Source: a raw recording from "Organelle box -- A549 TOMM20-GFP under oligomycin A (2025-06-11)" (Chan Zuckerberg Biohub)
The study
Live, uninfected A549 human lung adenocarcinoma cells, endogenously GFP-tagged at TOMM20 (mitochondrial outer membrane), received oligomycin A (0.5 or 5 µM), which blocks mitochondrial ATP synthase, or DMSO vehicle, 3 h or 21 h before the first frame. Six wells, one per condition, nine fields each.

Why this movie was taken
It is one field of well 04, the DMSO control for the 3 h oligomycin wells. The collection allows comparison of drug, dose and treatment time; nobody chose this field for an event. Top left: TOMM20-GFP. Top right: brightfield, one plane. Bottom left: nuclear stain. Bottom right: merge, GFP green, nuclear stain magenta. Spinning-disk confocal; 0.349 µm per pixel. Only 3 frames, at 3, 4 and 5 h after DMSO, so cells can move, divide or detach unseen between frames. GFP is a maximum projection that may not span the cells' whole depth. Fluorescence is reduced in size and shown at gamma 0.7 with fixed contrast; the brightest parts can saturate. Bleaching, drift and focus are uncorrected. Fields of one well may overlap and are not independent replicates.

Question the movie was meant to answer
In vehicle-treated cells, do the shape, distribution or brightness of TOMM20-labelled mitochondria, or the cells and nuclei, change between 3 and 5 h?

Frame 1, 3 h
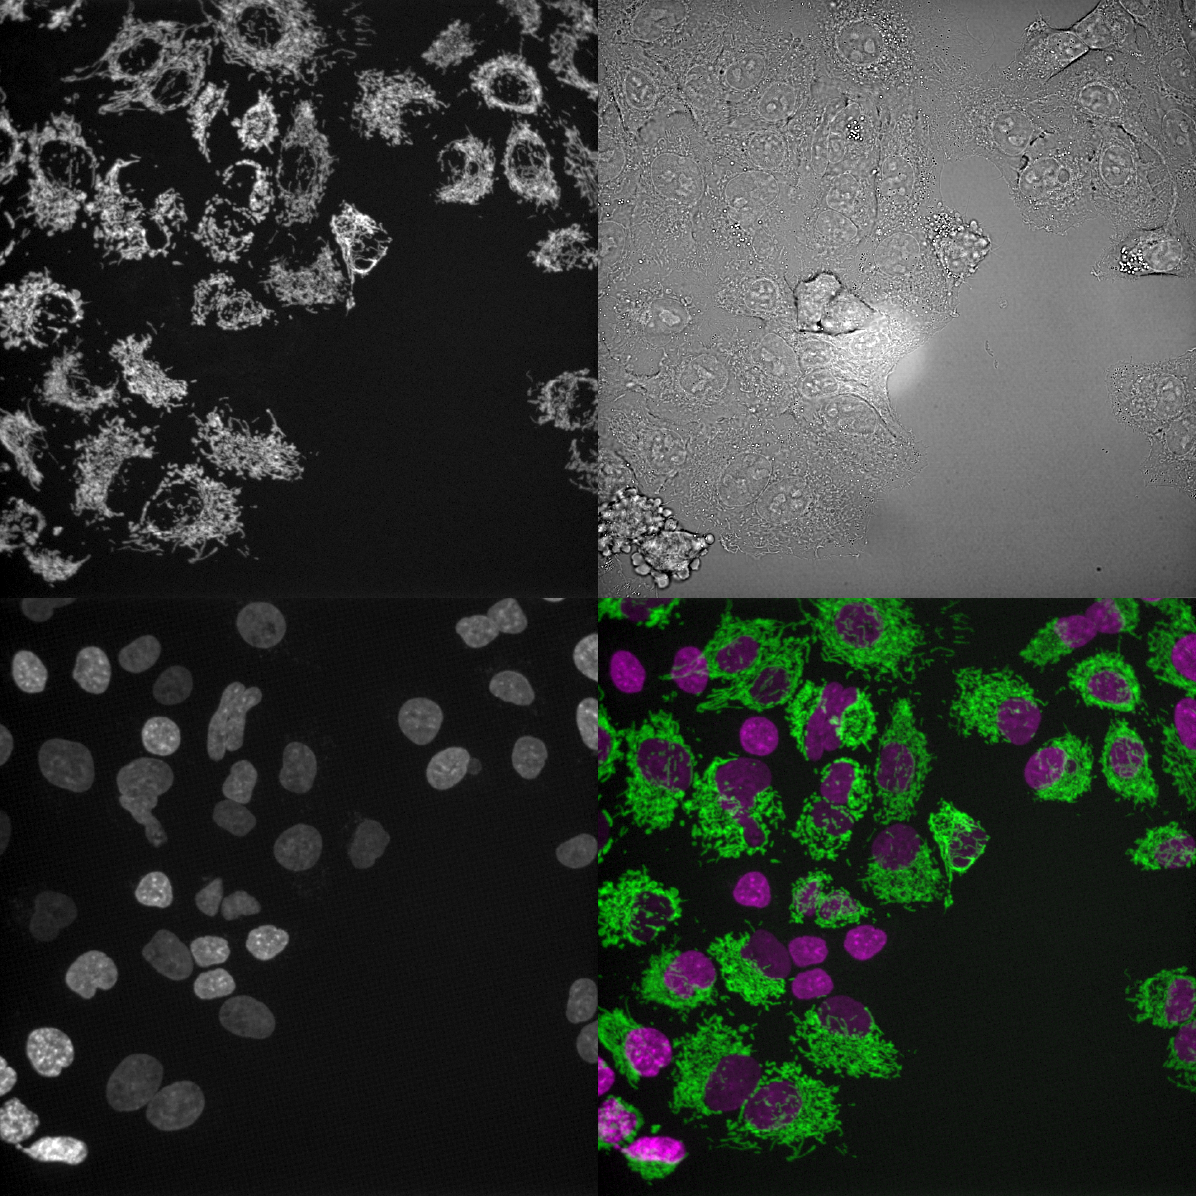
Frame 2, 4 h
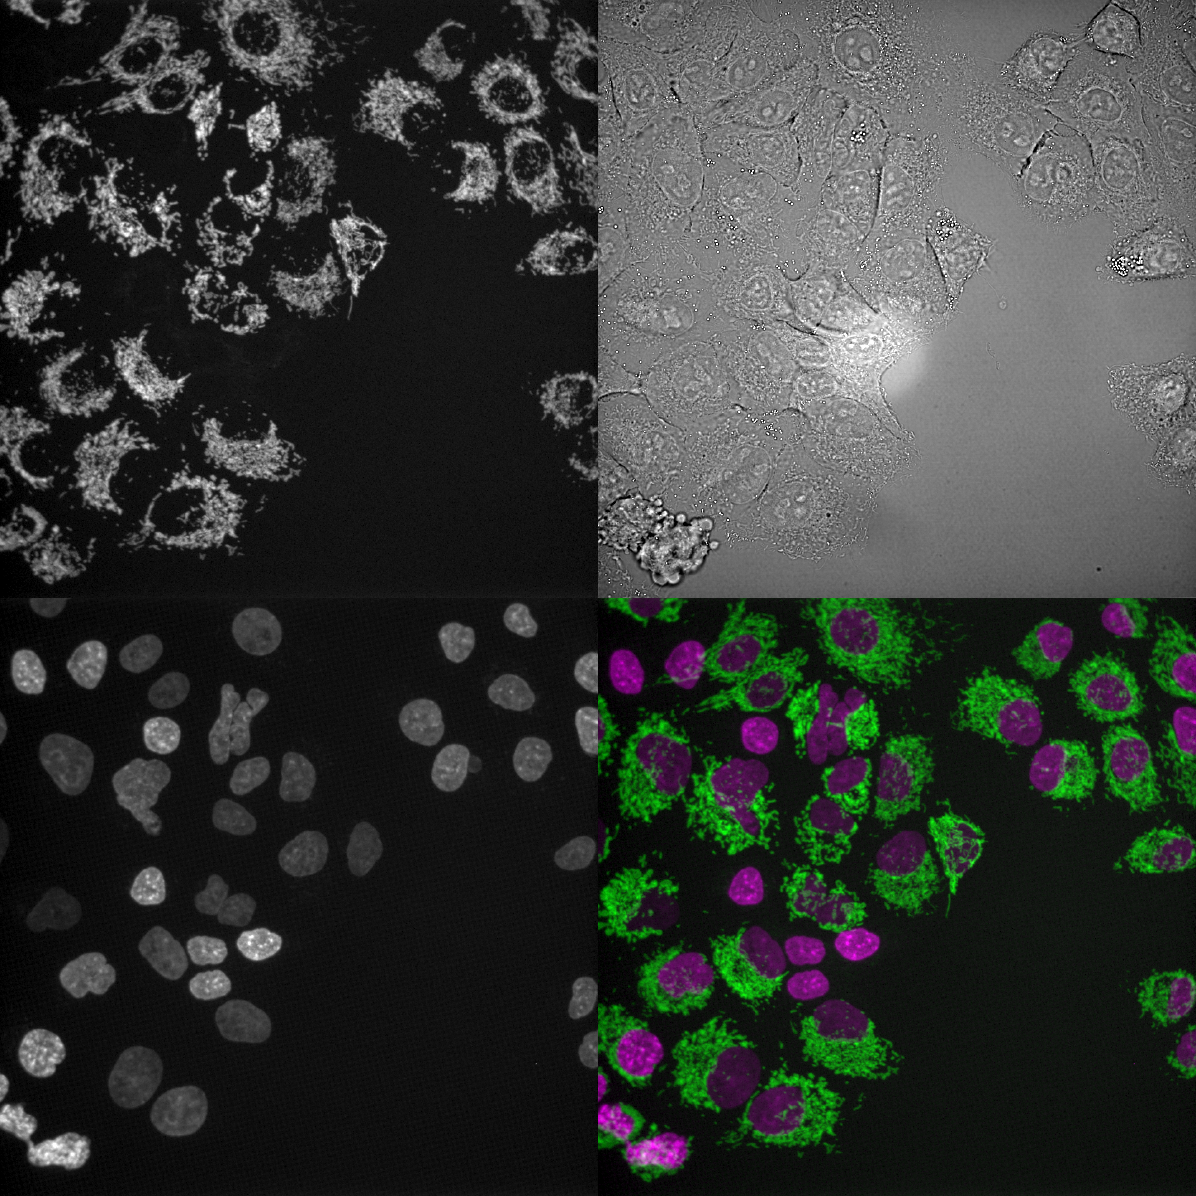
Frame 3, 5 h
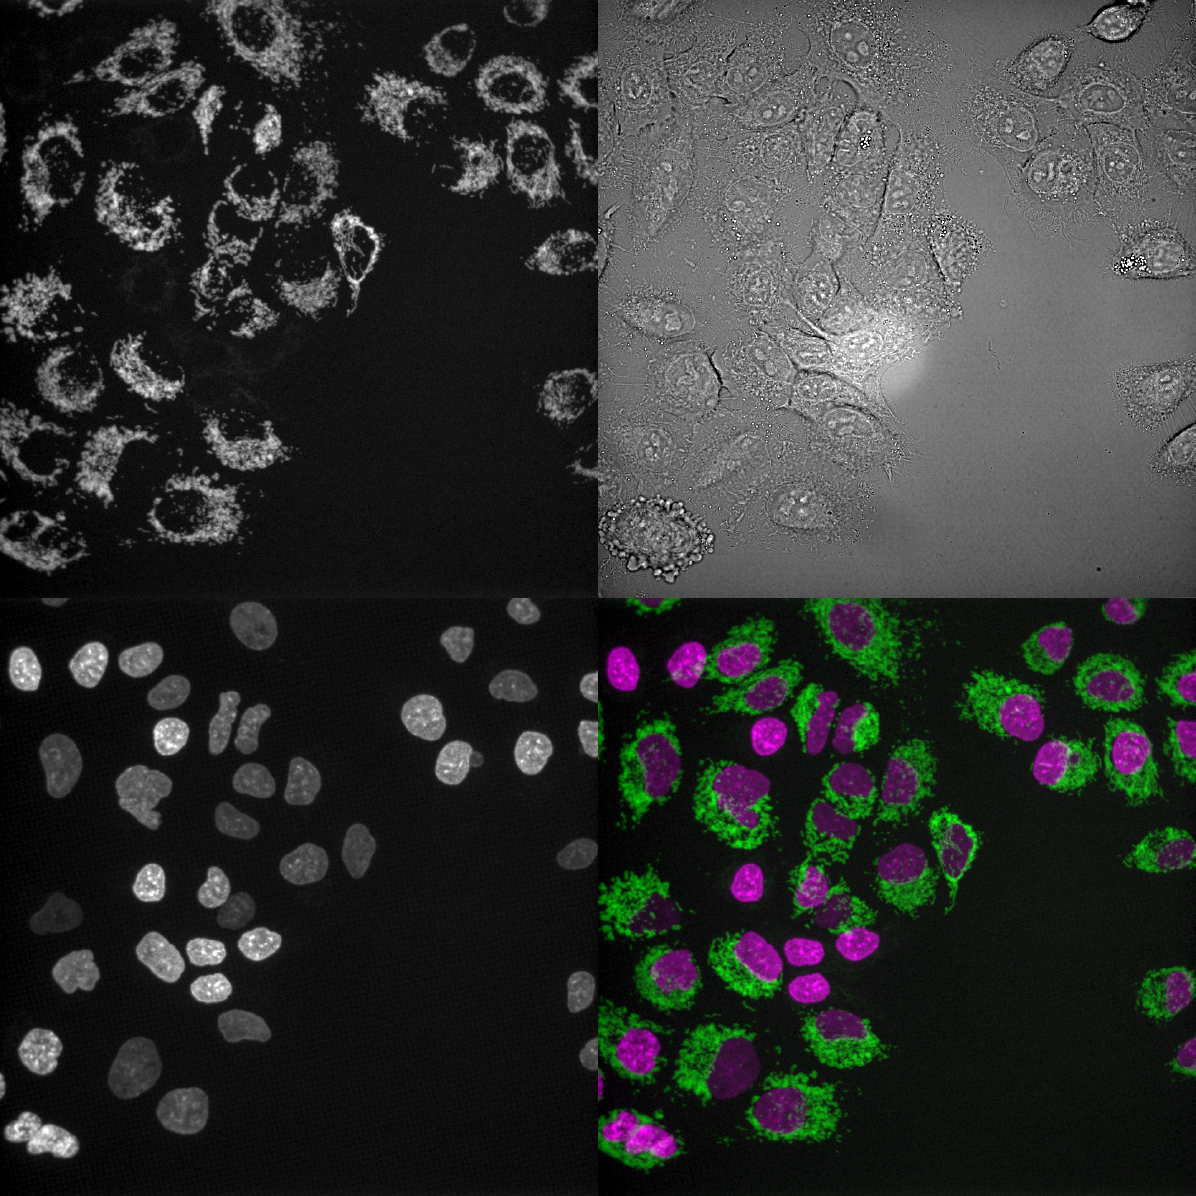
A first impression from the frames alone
Two blebbing bodies with bridged nuclei become one flatter, bleb-fringed body with touching nuclei. Seen: at 3 and 4 h, two blebbing bodies have bright, whole nuclei joined by a thin strand of stain. At 5 h there is one rounder, flatter outline fringed with blebs, two touching nuclei, and a TOMM20 network that is still organised. Known: chromatin in the cleavage plane can delay abscission or make the furrow regress. Inference: blebbing for at least two hours without nuclear fragmentation fits a failed division giving a binucleate cell better than ordinary apoptosis. Overlap, engulfment or slow death remain possible.

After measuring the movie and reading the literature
Two blebbing, DNA-linked cell bodies draw together
In one control field of cancer cells, two bubbling bodies whose nuclei seem joined by a thin thread of stain come to share one outline over two hours, but whether this was a failed division, one cell relaxing, or two overlapping cells was not tested.

The tests that would settle this finding cannot be run on these movies: there is no membrane, midbody or caspase marker, no z-stack, and nothing before 3 h. The tests that could be run did not separate failed division from its rivals.

What is seen is one event, in one field, and in none of five other movies opened. At 3 and 4 h two blebbing bodies lie in the lower-left corner with a cleft between them and a thin strand of nuclear stain joining their nuclei. At 5 h there is one flatter, bleb-fringed outline containing two touching nuclei. The narrow stretch shortens from about 5.9 to 3.8 µm, then becomes direct contact. The nuclei do not fragment.

My first control for the strand was partly circular, so I repeated it on every neighbouring pair in six movies. Across a gap, nuclei appear joined this strongly in 1 of 137 pair-frames, so blur is an unlikely cause. Among touching segments it happens in 23 of 100, although that class includes single nuclei split by the software. In the main movie itself a lobed pair that is one object at 3 and 4 h becomes two at 5 h. Touching or overlap, helped by projection, could therefore make such a strand.

The vanishing cleft is weaker still. Brightfield contrast between the nuclei falls from 23-29 to 11-14, but 77 of 100 touching and 82 of 137 gapped control pair-frames are just as smooth. Flattening of two neighbours would look the same. The mitochondrial network shared by both nuclei was already linked at 3 h, and many other pairs are linked as strongly. The frame edge cuts the upper nucleus until 5 h, so DNA content cannot help.

For this one event I put about 55% on a single connected unit, split evenly between an already binucleate or dumbbell-nucleated cell that relaxed (28%) and regression of an unfinished division (27%); 30% on two overlapping neighbours; and 15% on slow death or stress. Necked nuclei in undivided cells, and one lobed-nucleus cell that became bleb-fringed by 5 h in another DMSO field, support the first. Why the cells bleb is untested.

The nearest paper I opened filmed chromatin bridges leading to furrow regression and binucleate cells 4.6-12 h after anaphase onset (PMC3343085). All that would be new is persistent blebbing of such a pair, in one unproven case. The membrane predictions and 3D imaging mentioned in the record are the obvious next check.

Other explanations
1. Already binucleate or dumbbell-nucleated cell (about 28%). For: in other9 one lobed-nucleus cell is flat at 3 h and bleb-fringed at 5 h; TOMM20 linked at 3 h. Against: deep cleft at 3 and 4 h.
2. Two separate neighbours touching or overlapping, then flattening (about 30%, raised after). For: 23 of 100 touching controls joined as strongly; 77 of 100 show no more brightfield contrast than the 5 h frame; the overlap counter-example; a tapered tip of the lower nucleus over or against the upper would look like a strand. Against: strand at two times, common outline. Engulfment is included here; no vacuole or crescent nucleus seen.
3. Slow death or stress blebbing with collapse (about 15%). For: blebbing at every frame; nuclear mean 0.38-0.59 against a reference median of 0.22-0.24. Against: whole nuclei, organised TOMM20, flatter body at 5 h. Imaging stress is possible: single-nucleus median area falls 1441 to 1144 px in other4 (DMSO) and 1286 to 865 px in other5 (oligomycin 5 µM), though it stays 1393 to 1326 px in the main field. The cause is untested.

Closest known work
Nearest, opened (passages): PMC3343085. Live H2B-GFP HMECs; unbroken chromatin bridges led to furrow regression and binucleate cells 4.6-12 h after anaphase onset, with nuclear strings up to 21.3 h. Same: a strand between nuclei, then two nuclei in one outline. Different: division was filmed; HMECs; persistent blebbing is not in the passages read. Left as new: at most that such a pair blebs for two hours, in one event.
PMC12217976 (opened, passages): unresolved bridges give furrow regression and binucleation; BLM.
PMC5192180 (opened, passages): bridges and binucleate outcome in DLD1 cells with Aurora B S227A.
PMC6702736 (opened, passages): regression and binucleation of detached fibroblasts after re-adhesion.
PMC4910772 (opened, passages): carbon-nanotube bridges block cytokinesis and give binucleate cells.
PMC8699595, PMC3411112 (not opened; abstracts only): abscission checkpoint reviews.

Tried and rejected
First stain-link control (17-44 in 11 pairs): withdrawn as partly circular; replaced by a check.
Loss of the brightfield cleft as evidence of fusion: rejected (77 of 100 and 82 of 137 controls equally smooth).
TOMM20 continuity as evidence of shared cytoplasm: rejected.
Total DNA as a test of ploidy: rejected, upper nucleus cut by the frame edge and stain variable.
Automatic brightfield outline: failed, filled the search box; outlines judged by eye.
Automatic splitting at 5 h: failed in a check, redone with manual seeds in a check.
Drift: at most 0.4 px. Saturation: 19-62 pixels inside the event, not at the strand (strand grey 77-92).
Mitotic chromatin: rejected by texture against a metaphase plate in other5.
Could the data processing produce it? Projection could: it can merge a touching or overlying nuclear tip into a strand and stack two TOMM20 layers. Edge cropping hides part of the upper body at 3 and 4 h. Hourly sampling hides the transition. The two-to-one change in brightfield is a single plane, so it is not a projection effect, but focus or flattening could hide a border.

